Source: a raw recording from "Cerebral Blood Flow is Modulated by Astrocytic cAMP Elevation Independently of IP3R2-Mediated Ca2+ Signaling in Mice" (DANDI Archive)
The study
The authors ask whether raising cAMP in mouse cortical astrocytes, which wrap brain vessels, changes vessel diameter, and whether this needs calcium release through IP3R2. bPAC, a bacterial enzyme that makes cAMP under blue light, is expressed in astrocytes by AAV; control mice and IP3R2 knockouts are compared.

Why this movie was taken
It is one of many recordings, here a comparison-group control for the bPAC mice: male, 12 weeks, ketamine-xylazine anaesthesia. The raw file lists an Itpr2 strain, so the exact genotype is unsure. A one-photon macroscope views somatosensory cortex from above; albumin-mScarlet labels plasma, so surface vessels are bright. Left: fluorescence. Right: smoothed change from the first 18 s, -5.4% (black) to +5.4% (white), mid-grey none. Bright lines along both walls mean widening, dark lines narrowing; one of each means movement. Blue light: 18.9 to 19.9 s; its camera leak can dim all vessels. The clip runs 0 to 119.2 s, 150 frames 0.8 s apart, each averaging 4 raw frames (5 Hz). It is an excerpt (raw frames 231-830 of 1600), with sideways shifts corrected and broad brightness changes divided out. Scale not recorded.

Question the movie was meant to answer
Does the brightness or width of surface vessels change over the recording in a control mouse given a 1 s blue-light pulse, and if so, where and when?

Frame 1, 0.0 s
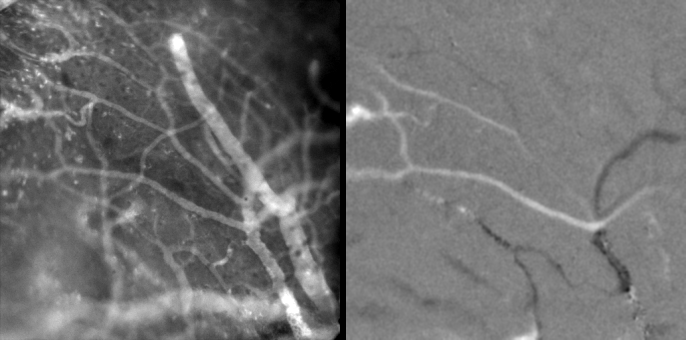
The surface vessels of somatosensory cortex carry blood over a tissue whose astrocytes wrap the vessels with endfeet. Albumin-mScarlet stays in the plasma and red cells exclude it, so a vessel's brightness reports how much plasma it holds, through both its calibre and its haematocrit. Arterioles set their width with smooth muscle, which in other work responds to neuronal activity and also oscillates spontaneously. The astrocytic share is disputed: light-evoked astrocytic calcium left vessel diameter unchanged in anaesthetised mice (PMC10487464). Venules mostly collect blood passively. The wide, straight trunk with converging branches is probably a vein, though flow direction cannot be read here. The study asks whether astrocytic cAMP made by bPAC changes vessel diameter; this control tests what a blue pulse and time alone do under ketamine-xylazine.

The network is perfused and, 18.9 s before light, already uneven. One long branch is several percent above its early average along its length to the junction, and the brightening continues into a neighbouring branch, while the segment beyond the junction and a curved branch are below theirs. These changes fill the lumen rather than lining both walls, so they probably reflect shifting red-cell content or flow partition more than dilation or constriction. They are spontaneous, and set the background for judging any light response.

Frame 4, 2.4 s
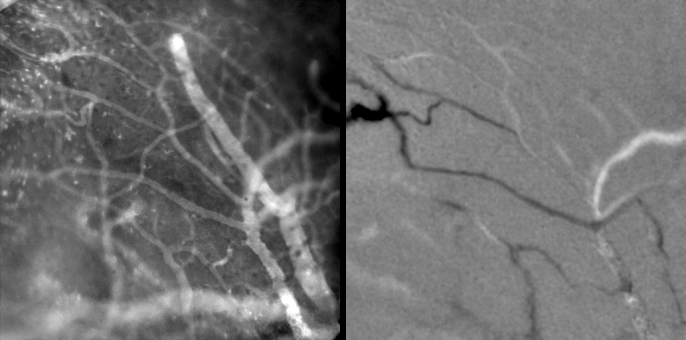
The cortical veins are probably carrying a slug of blood richer in red cells. Albumin-mScarlet, above its early average in the long branch at first, drops below it first in the cluster at the edge of the field and its connecting limb. The drop then enters the long branch where the limb joins and reaches the junction beside the trunk by 2.4 s. The long branch's own upstream stretch does not darken with it, so the low-plasma blood comes in from the limb. At 1.6 s the dark line beyond the confluence is thin, perhaps two inflows running side by side before mixing.

This convergence toward the trunk supports a venous tree, and corrects my statement that flow direction could not be read. The curved branch meanwhile swings from below to above its average, so its supply varies separately. Changes fill lumens without paired wall lines and spread within a second or two, favouring transported blood over constriction. All precede the light by over 16 s.

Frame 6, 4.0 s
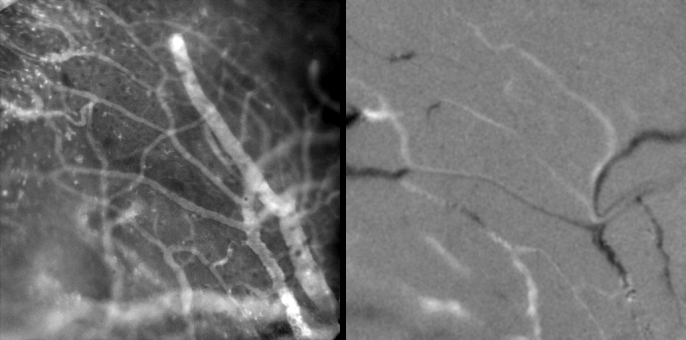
Blood with more plasma is probably washing the low-plasma slug out of the venous tree. The connecting limb fades by 3.2 s while the long branch below it stays dark, and by 4.0 s the limb and much of the cluster are above their early average. This sequence supports transport toward the trunk. The segment past the junction follows a different course: at 2.4 s its far end has dropped while the part beside the junction has not, and only by 3.2 s is it dark throughout. The drop enters from the far end, where a thin looping twig also carrying low-plasma blood joins, so this segment is probably a separate inflow and not the tree's outlet.

The long branch's own upstream stretch now darkens, so its two supplies have exchanged roles. Just below their confluence, a bright strip lies on the limb's side and a dark one on the other. The curved branch has also fallen below average, and runs dark beside a bright neighbouring tributary to the junction. One bright and one dark edge could mean movement, but each strip continues from its own inflow, so unmixed laminar streams fit better.

The tortuous twig clears from its cluster end, suggesting the cluster feeds it as well as the limb, perhaps through a venous anastomosis. Nothing here requires a diameter change, and the light is still about 15 s away.

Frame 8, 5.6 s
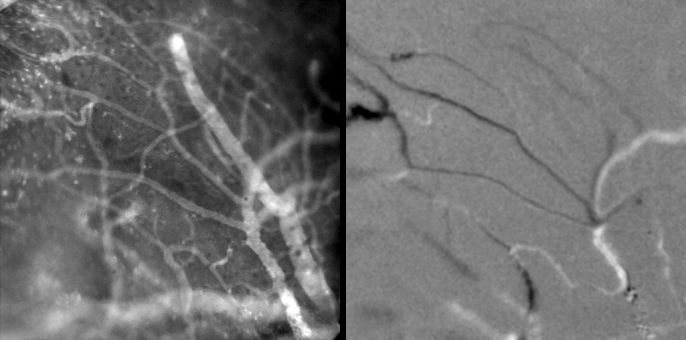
The venous tree is probably passing a second red-cell-rich slug. The edge cluster and its limb darken strongly by 5.6 s, and the long branch below their confluence is dark to the junction, while its own upstream stretch has brightened. An oblique branch darkens first at its far end, then all the way to the junction. The curved branch and its neighbouring tributary have swapped, plasma-rich against plasma-poor, in 1.6 s, again favouring separate streams over wall movement.

Plasma is entering the segment past the junction from the opposite end. Its far end brightens by 4.8 s together with the looping twig that joins it there, and the brightness reaches the junction by 5.6 s, where most other inflows are dark. This supports my reading of the segment as an inflow, though 0.8 s sampling could hide a fast slug crossing the other way. The outlet is not evident here.

In another vessel, low-plasma blood advances from the lower edge toward a fork whose looping twig stays bright. That divergence could mark an arteriole. No paired wall lines appear, 13 s before light.

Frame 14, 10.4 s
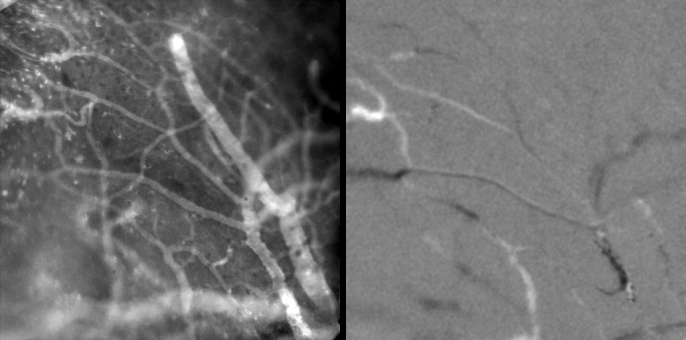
An arteriole is probably distributing alternating plasma-rich and red-cell-rich blood. In the forked vessel a low-plasma patch enters the stem from the lower edge at 8.0 s, fills the fork by 8.8 s, and occupies the looping twig and the opposite arm by 9.6 s. By 10.4 s it is farther out along that arm, toward the long vein, while plasma-rich blood refills the stem. The patch divides at the fork, which fits an arteriole, although a link between two venules could also divide flow.

The stem and the long vein's upstream stretch each reverse roughly every 3 to 4 s. A shared rhythm in flow or haematocrit is possible, but 0.8 s sampling could disguise a faster one. Below the confluence, the long vein at 10.4 s again carries unlike streams from its bright limb and dark upstream stretch.

The segment keeps filling from its far end. Low-plasma blood lies in its middle and far parts at 7.2 s and has moved beside the junction by 8.0 s, with plasma behind it; another drop enters from the looping twig at 10.4 s. It behaves as an inflow on the twig's schedule. No lasting paired wall lines appear; light is 8.5 s away.

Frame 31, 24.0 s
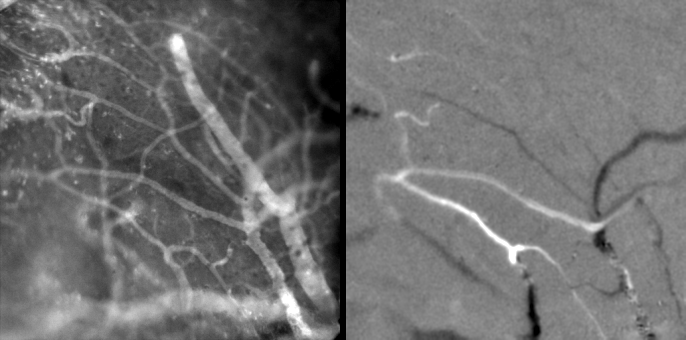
A plasma-rich, red-cell-poor column has probably entered the link between the forked vessel and the long vein, reversing the link's flow. Until about 13.6 s patches in this link move from the fork toward the vein. They then slow, and by 16 s little moves: the link is beaded with red-cell clumps and plasma gaps that lie in the same places from 18.4 to 20.0 s, so flow has nearly stopped. By 23.2 s plasma is entering from the vein's confluence, and by 24.0 s the link is well above its early average as far as the fork; the looping twig and the vein's lower stretch are also bright, while the fork's stem is dark. The brightening fills the lumen, so redistributed red cells fit better than dilation, though widening of this thin vessel is not excluded.

Because the link joins the two and can run either way, my separate arteriole and vein labels are now doubtful; both may belong to one anastomosing network.

During the pulse the vessels dim together by only about 0.2% in one frame, which fits camera leak. The link slows before the pulse, so light did not start the stall; whether it influenced the restart is unproven. No network-wide width change follows.

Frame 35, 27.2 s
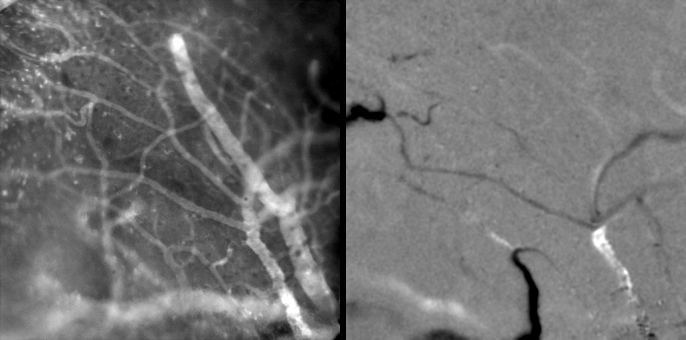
Plasma-rich blood probably crosses from the link through the fork and looping twig into the segment past the junction. The link dims from its vein end at 24.8 s while the looping twig brightens along its length. By 25.6 s the segment is bright where the twig enters, and by 26.4 s the brightness reaches the junction. This repeats the inflow seen before the light and names its source. The short limb running from the junction toward the trunk is now the likelier outlet, since at 24.0 s it carries a bright stream continuing from the long vein beside a darker one.

Meanwhile, red-cell-rich blood sits in the fork's stem behind a beaded front until 25.6 s, then fills it by 27.2 s and starts into the looping twig. The two feeds probably compete at the fork, so small pressure shifts could change its supply. The cluster and limb darken at 26.4 s and the long vein by 27.2 s, repeating the pre-light pattern. No paired wall lines indicate dilation 7 s after light.

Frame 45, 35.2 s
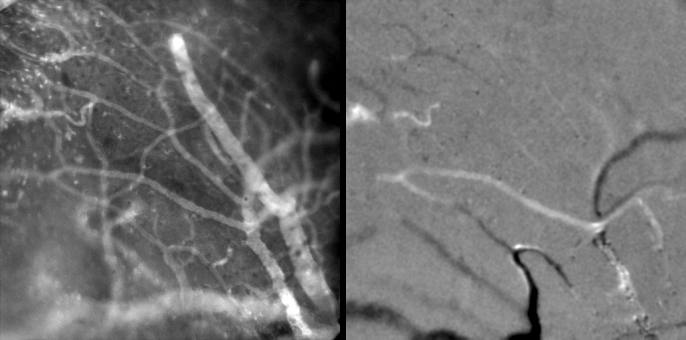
Red-cell-rich blood now probably stays in the fork's stem instead of alternating with plasma-rich blood: the stem remains strongly below its early average in the frames from 27.2 to 35.2 s. The bottom-edge vessel and a straight branch beside the stem also stay dark from 28.8 s, so a longer-lasting haematocrit shift may be reaching this side of the network. Narrowing is unlikely: the stem's fluorescence falls by up to about 8%, tissue background included, yet its two edges keep their places and it is measurably no narrower. By 35.2 s its one bright edge fits a plasma-rich stream or slight movement, not dilation.

The looping twig delivers low-plasma blood to the far end of the segment by 28.8 s; the drop nears the junction by 29.6 s, and another follows at 32.0 to 32.8 s, strengthening the inflow reading. The link darkens from its vein end at 32.0 s, then toward the fork.

The long vein keeps alternating as before the light, so a light effect remains unproven 15 s after the pulse.

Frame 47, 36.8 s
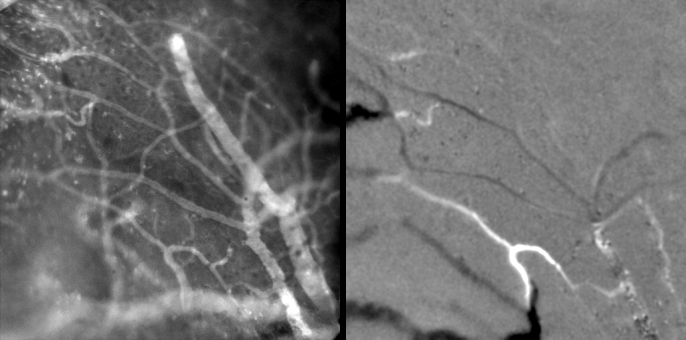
Plasma-rich blood from the link has probably taken over the fork and reversed flow in its stem, which earlier filled from the lower edge. By 36.0 s the link is strongly above its early average from the long vein to the fork, and a bright stream turns down one side of the still-dark stem. By 36.8 s it fills most of the stem, with dark blood remaining only at the lower end, while the looping twig is bright to the segment. A travelling front that fills lumens favours transport over dilation, and the supply switch I proposed at the fork gains support. My longer-lasting haematocrit shift does not hold for the stem, though the straight branch beside it and the bottom-edge vessel stay dark.

At the confluence, the link appears to take the upstream stretch's plasma-rich stream, while red-cell-rich blood arriving through the limb enters the long vein by 36.8 s. Unequal partition of unmixed streams would explain this. It begins about 16 s after the light and resembles the pre-light exchanges, so no light effect is shown.

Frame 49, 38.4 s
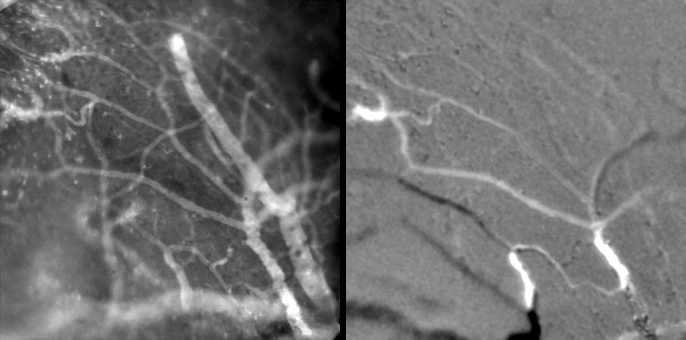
A plasma-rich bolus is probably leaving the edge cluster through the limb and down the long vein, while red-cell-rich blood from the vein's upstream stretch diverts into the link. At 37.6 s the upstream stretch's dark front has crossed the confluence and the link's start has darkened. By 38.4 s the darkness reaches the fork, while cluster, limb and long vein are bright to the junction. This repeats the partition at 36.8 s with the two feeds exchanged, so the link mainly draws on the upstream stretch.

The stem still holds plasma-rich blood, its upper end now just below the fork, which fits downward flow but could be stalling. The looping twig fades with one bright and one dark edge near the fork, probably unmixed streams. Its earlier bright blood enters the segment at 37.6 s and nears the junction by 38.4 s, again favouring inflow, although the long vein's bolus may contribute.

The bottom-edge vessel and straight branch stay dark; nothing distinguishes these exchanges from those before the light.

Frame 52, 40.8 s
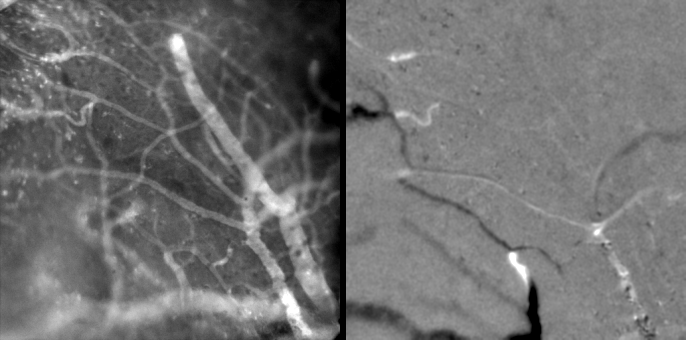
Plasma-rich blood probably drains from the segment into the junction and leaves through the short limb toward the trunk. The segment returns to its early average from its far end by 39.2 s and nearly to the junction by 40.0 s, although the long vein is still bright. This is the clearest support yet for inflow through the segment.

Red-cell-rich blood has probably reversed the stem's flow again, advancing as a wedge from the lower edge until the remaining plasma occupies only the upper part by 40.8 s. The link stays dark even though its presumed source, the upstream stretch, brightens at 39.2 to 40.0 s, so its contents may be moving slowly and my claim that it mainly draws on that stretch is weakened. Its dark blood creeps along the looping twig.

The cluster and then the limb darken by 40.8 s, giving the long vein a dark stream beside a bright one, while the tortuous twig stays bright, perhaps nearly stagnant. No paired wall lines appear 21 s after light.

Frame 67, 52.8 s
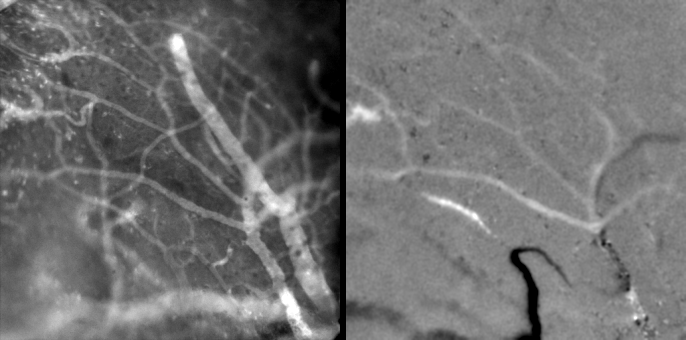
Red-cell-rich blood from the lower edge has probably won the competition at the fork, taking over both the stem and the looping twig. At 43.2 to 46.4 s the stem carries dark and bright columns one behind another, partly overlapping, while the link still delivers plasma: a plasma column fills the link at 43.2 s, and its tail passes the fork into the looping twig by 44.8 s. From 48.8 s stem and twig are dark throughout. A new plasma bolus enters the link from the long vein at 51.2 s and lies mid-link, short of the fork, at 52.8 s, moving or perhaps slowed by the stem's inflow.

The segment is dark from about the twig's entry to the junction while its far end stays bright, supporting inflow. The long vein is uniformly bright at 52.8 s because limb and upstream stretch are both plasma-rich.

The stem's contrast against the tissue falls to roughly a third of its early value, but its outline is no narrower, so higher haematocrit explains the loss better than constriction. The trunk's width stays within about 1% of its early value, and no network-wide width change appears 33 s after light.

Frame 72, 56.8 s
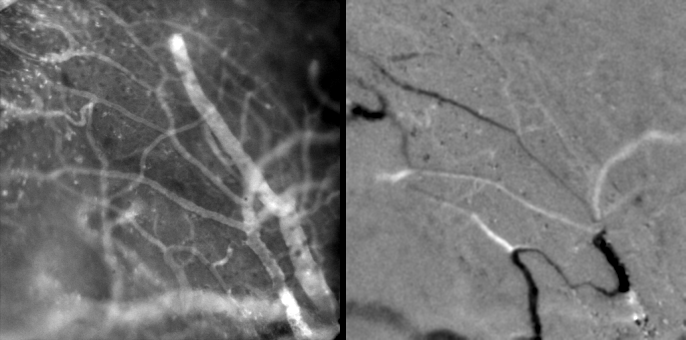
The plasma bolus in the link has probably been held up by the stem's red-cell-rich inflow, then pushed on to the fork. From 52.8 to 55.2 s it lies in nearly the same place, breaking into beads while its front creeps toward the fork; by 56.0 s it reaches the fork, and by 56.8 s its tail has moved up too. The stem stays dark, but the looping twig's dark column thins, perhaps because a plasma stream is entering along one side.

The twig's low-plasma blood meets the segment by 53.6 s, and the segment is strongly dark to the junction by 56.8 s. Its sharp boundary at the twig's entry supports feeding by the twig, and the order agrees: the darkening deepens at the twig's entry by 56.0 s and the part beside the junction follows last. The long vein is near or above its early average throughout, so it does not supply this low-plasma blood.

Elsewhere the cluster and limb keep alternating, the oblique branch darkens, and the curved branch turns plasma-rich. No paired wall lines appear 37 s after light.

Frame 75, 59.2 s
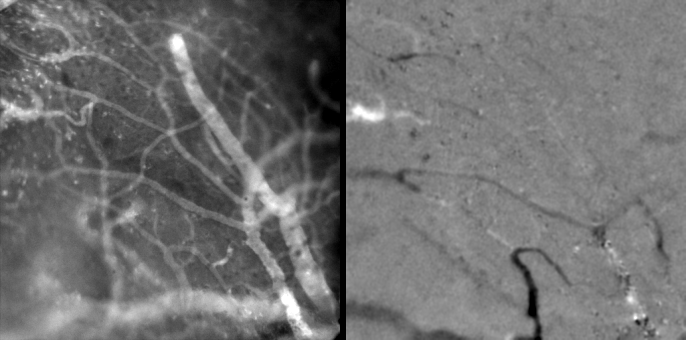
The segment is probably draining its red-cell-rich blood into the junction. Its strong darkness, complete at 57.6 s, has cleared by 58.4 s from the twig's entry, remains only beside the junction, and is gone by 59.2 s. Both the leading and the trailing edge have now travelled from the twig's entry to the junction. Meanwhile the short limb darkens, with a dark line continuing along the trunk's far side. That fits outflow as an unmixed stream, although a single dark edge could also be slight movement.

The link's plasma bolus probably passed the fork by 57.6 s and briefly flushed the looping twig. The stem's red-cell-rich blood then advances again, reaching about halfway along the twig by 59.2 s, as low-plasma blood from the upstream stretch enters the link.

The cluster turns plasma-rich first beside the limb, while its edge stays dark until after 58.4 s, suggesting more than one feed. The tortuous twig brightens afterward. No paired wall lines appear 39 s after light.

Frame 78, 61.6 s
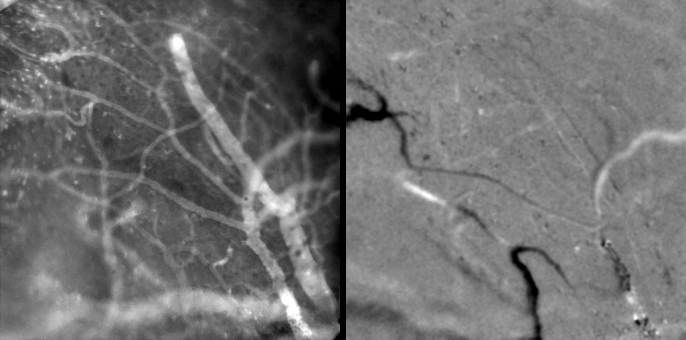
The link is probably drawing on the long vein's upstream stretch, carrying that vessel's alternating blood toward the fork as discrete slugs. Low-plasma blood present in the upstream stretch and link entrance at 59.2 s moves down the link, and plasma that brightens the confluence at 60.8 s follows it as a detached slug by 61.6 s. This restores the source I had doubted at 40.8 s. The link flows more slowly than the long vein, which brightens to the junction while the slug remains mid-link. The stem stays dark, and its red-cell-rich inflow may be holding this column back.

At 60.8 s the cluster darkens first along a looped branch beside the limb, while plasma remains at its edge, so that branch is probably a second feed. By 61.6 s the whole cluster and limb are dark, and the tortuous twig begins darkening from the cluster end.

The short limb brightens with the long vein's plasma at 60.8 s, supporting it as outlet. The curved branch then turns plasma-rich along its length. These lumen-filling swings, 42 s after light, show no dilation.

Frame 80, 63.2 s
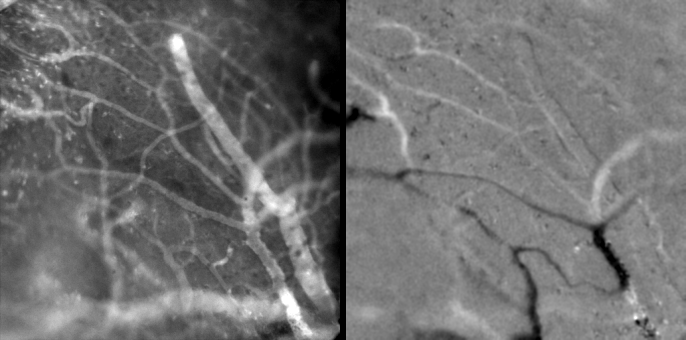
The edge cluster's looped side branch is probably now feeding plasma-rich blood into the limb on its own. By 63.2 s the looped branch and limb are bright to the confluence while the cluster's edge stays dark, which strengthens the two-feed reading. The upstream stretch turns dark at the same time, so the long vein again carries a narrow dark stream from that side. The tortuous twig's low-plasma column clears from the cluster end first, so it flows away from the cluster.

The link's plasma slug is gone by 62.4 s, leaving a faint bright spot at the entrance. It dispersed, moved on quickly or slipped back, so I overstated steady, slow flow there.

The looping twig's dark column reaches the segment by 62.4 s, where the darkening is deepest at the twig's entry; by 63.2 s the whole segment is dark. Low-plasma blood in the long vein reaches the junction at about the same time, but the order within the segment still points to inflow from the twig. The segment changes far more than the twig, probably because the thin twig adds little signal above the blurred background. No paired wall lines appear 43 s after light.

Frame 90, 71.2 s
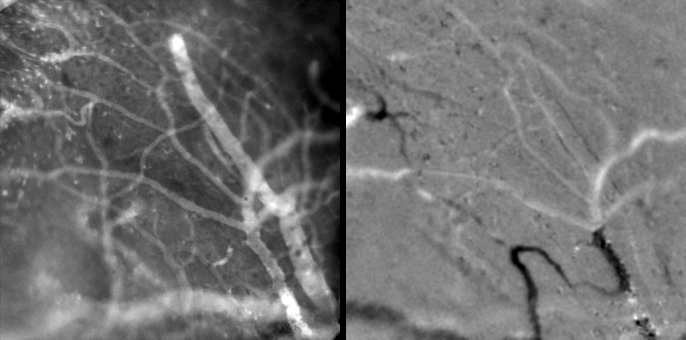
The segment is probably still draining toward the junction, fed from the fork. By 65.6 s a continuous column of low-plasma blood runs from the fork's stem through the looping twig into the segment, while the long vein is near its early average. By 67.2 s the segment clears from the twig's entry and stays dark beside the junction. At 69.6 s the long vein sends a dark stream through the short limb toward the trunk, yet the segment stays relatively pale. By 71.2 s these states reverse, and the stem and twig are strongly dark.

The limb and upstream stretch repeatedly carry opposite contents, switching within 0.8 s at times, so sampling may disguise a faster rhythm. The link keeps a slower record: dark slugs, then a plasma slug from the confluence, creep toward the fork, restoring slow transport as likely.

These lumen-filling exchanges, 51 s after light, show no paired wall lines.

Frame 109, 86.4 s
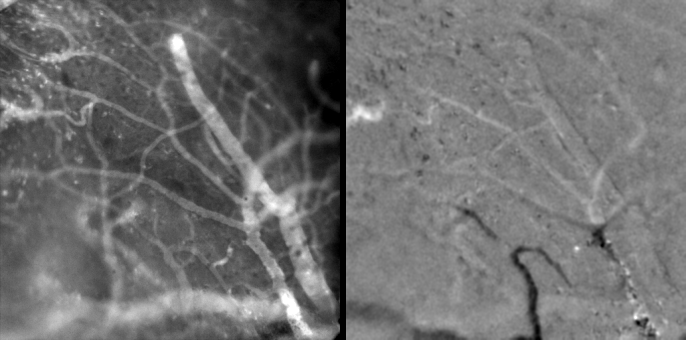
Red-cell-rich blood probably makes a complete passage from the fork's stem through the looping twig and segment to the junction. At 78.4 s the low-plasma column stops just below the fork and the segment is bright beside the junction. By 81.6 s stem and twig are dark and the segment is darkening at the twig's entry; by 84.0 s the segment is dark throughout, and by 86.4 s only its junction end is. The long vein is slightly bright at 84.0 s, so it does not supply the drop.

The link probably reverses again, now draining from the fork toward the vein. From 79.2 to 82.4 s plasma from the vein still moves down it, but stops short of the fork. By 84.0 s a dark front leaves the fork in the opposite direction, reaches mid-link by 84.8 s and stays near there to 86.4 s. The stem's inflow has therefore begun pushing back the link's contents, 64 s after the light.

The stem nearly recovers at 76.0 s, with plasma at its lower end, as the bottom-edge vessel's darkness eases. Its low-plasma supply is therefore reversible, favouring haematocrit over sustained narrowing. The curved branch's plasma excess fades. Lumen-filling exchanges persist without paired wall lines.

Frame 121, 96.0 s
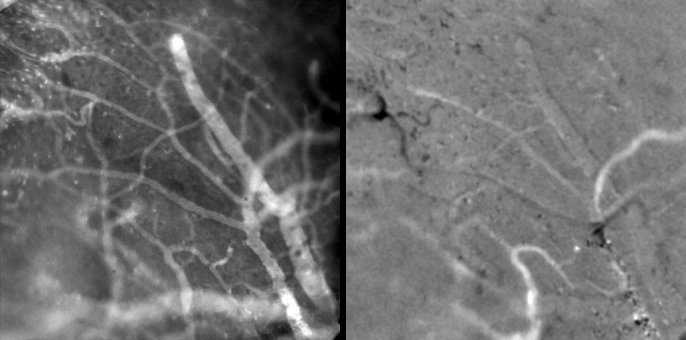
The vessel at the lower edge has probably switched from red-cell-rich to plasma-rich blood, and now feeds it through the fork. That vessel brightens from 91.2 s and the stem's lower part pales by 94.4 s. By 96.0 s stem, looping twig and the segment's entry are above their early average, as is the straight branch beside the stem. The stem reappears clearly in fluorescence within 1.6 s, and this edge-first sequence, with the stem no narrower while it was dark, favours haematocrit over relaxation of a narrowed vessel, though a small calibre change could be hidden.

Before this, low-plasma blood fills the twig to the segment by 89.6 s. The segment is darkest at 91.2 s while the long vein is bright, so the vein is not its source; clearing toward the junction further supports inflow. The link's dark column, held at mid-link, moves on by 88.8 s and lies at the vein end by 90.4 s. The link is thus probably draining from the fork into the long vein, opposite to its direction for most of the time since the light.

Limb and upstream stretch still alternate, and the curved branch regains its plasma excess. No paired wall lines appear 76 s after light.

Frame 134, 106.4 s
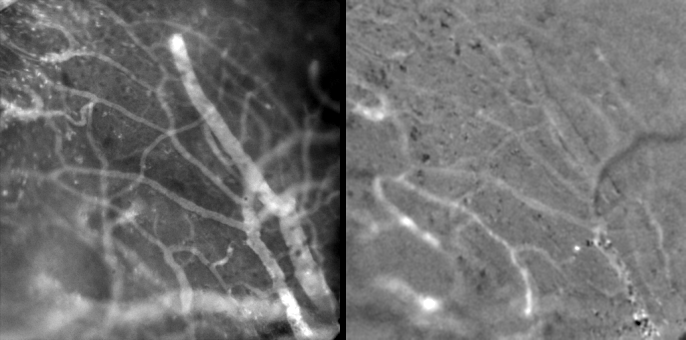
Plasma from the lower-edge vessel is probably passing up the stem, through the fork and along the link toward the long vein. The plasma that filled the stem by 96.0 s occupies the fork end of the link at 96.8 s and most of the link by 97.6 s. By 100.0 s the stem has faded while the link's vein half is still bright, and at 100.8 s a second plasma pulse from the bottom-edge vessel refills the stem. The long vein carries low-plasma blood from 98.4 to 100.8 s, so it cannot be the link's source. The stem stays bright to 106.4 s although the bottom-edge vessel dims, so another feed near its lower end is possible.

A second side branch beside the link's vein end fills by 104.0 s, a tributary from the field's edge joins it by 105.6 s, and plasma slugs move along toward the straight branch by 106.4 s. The upstream stretch or the edge tributary is the likelier source, because link blood returning this way to the stem would have to flow round a closed loop.

A strong red-cell-rich slug leaves the cluster and fills limb and long vein by 99.2 s; the upstream stretch then carries another. The segment's drop at 100.0 s again begins at the twig's entry. The curved branch finally turns red-cell-rich. These lumen-filling exchanges show no paired wall lines 87 s after light.

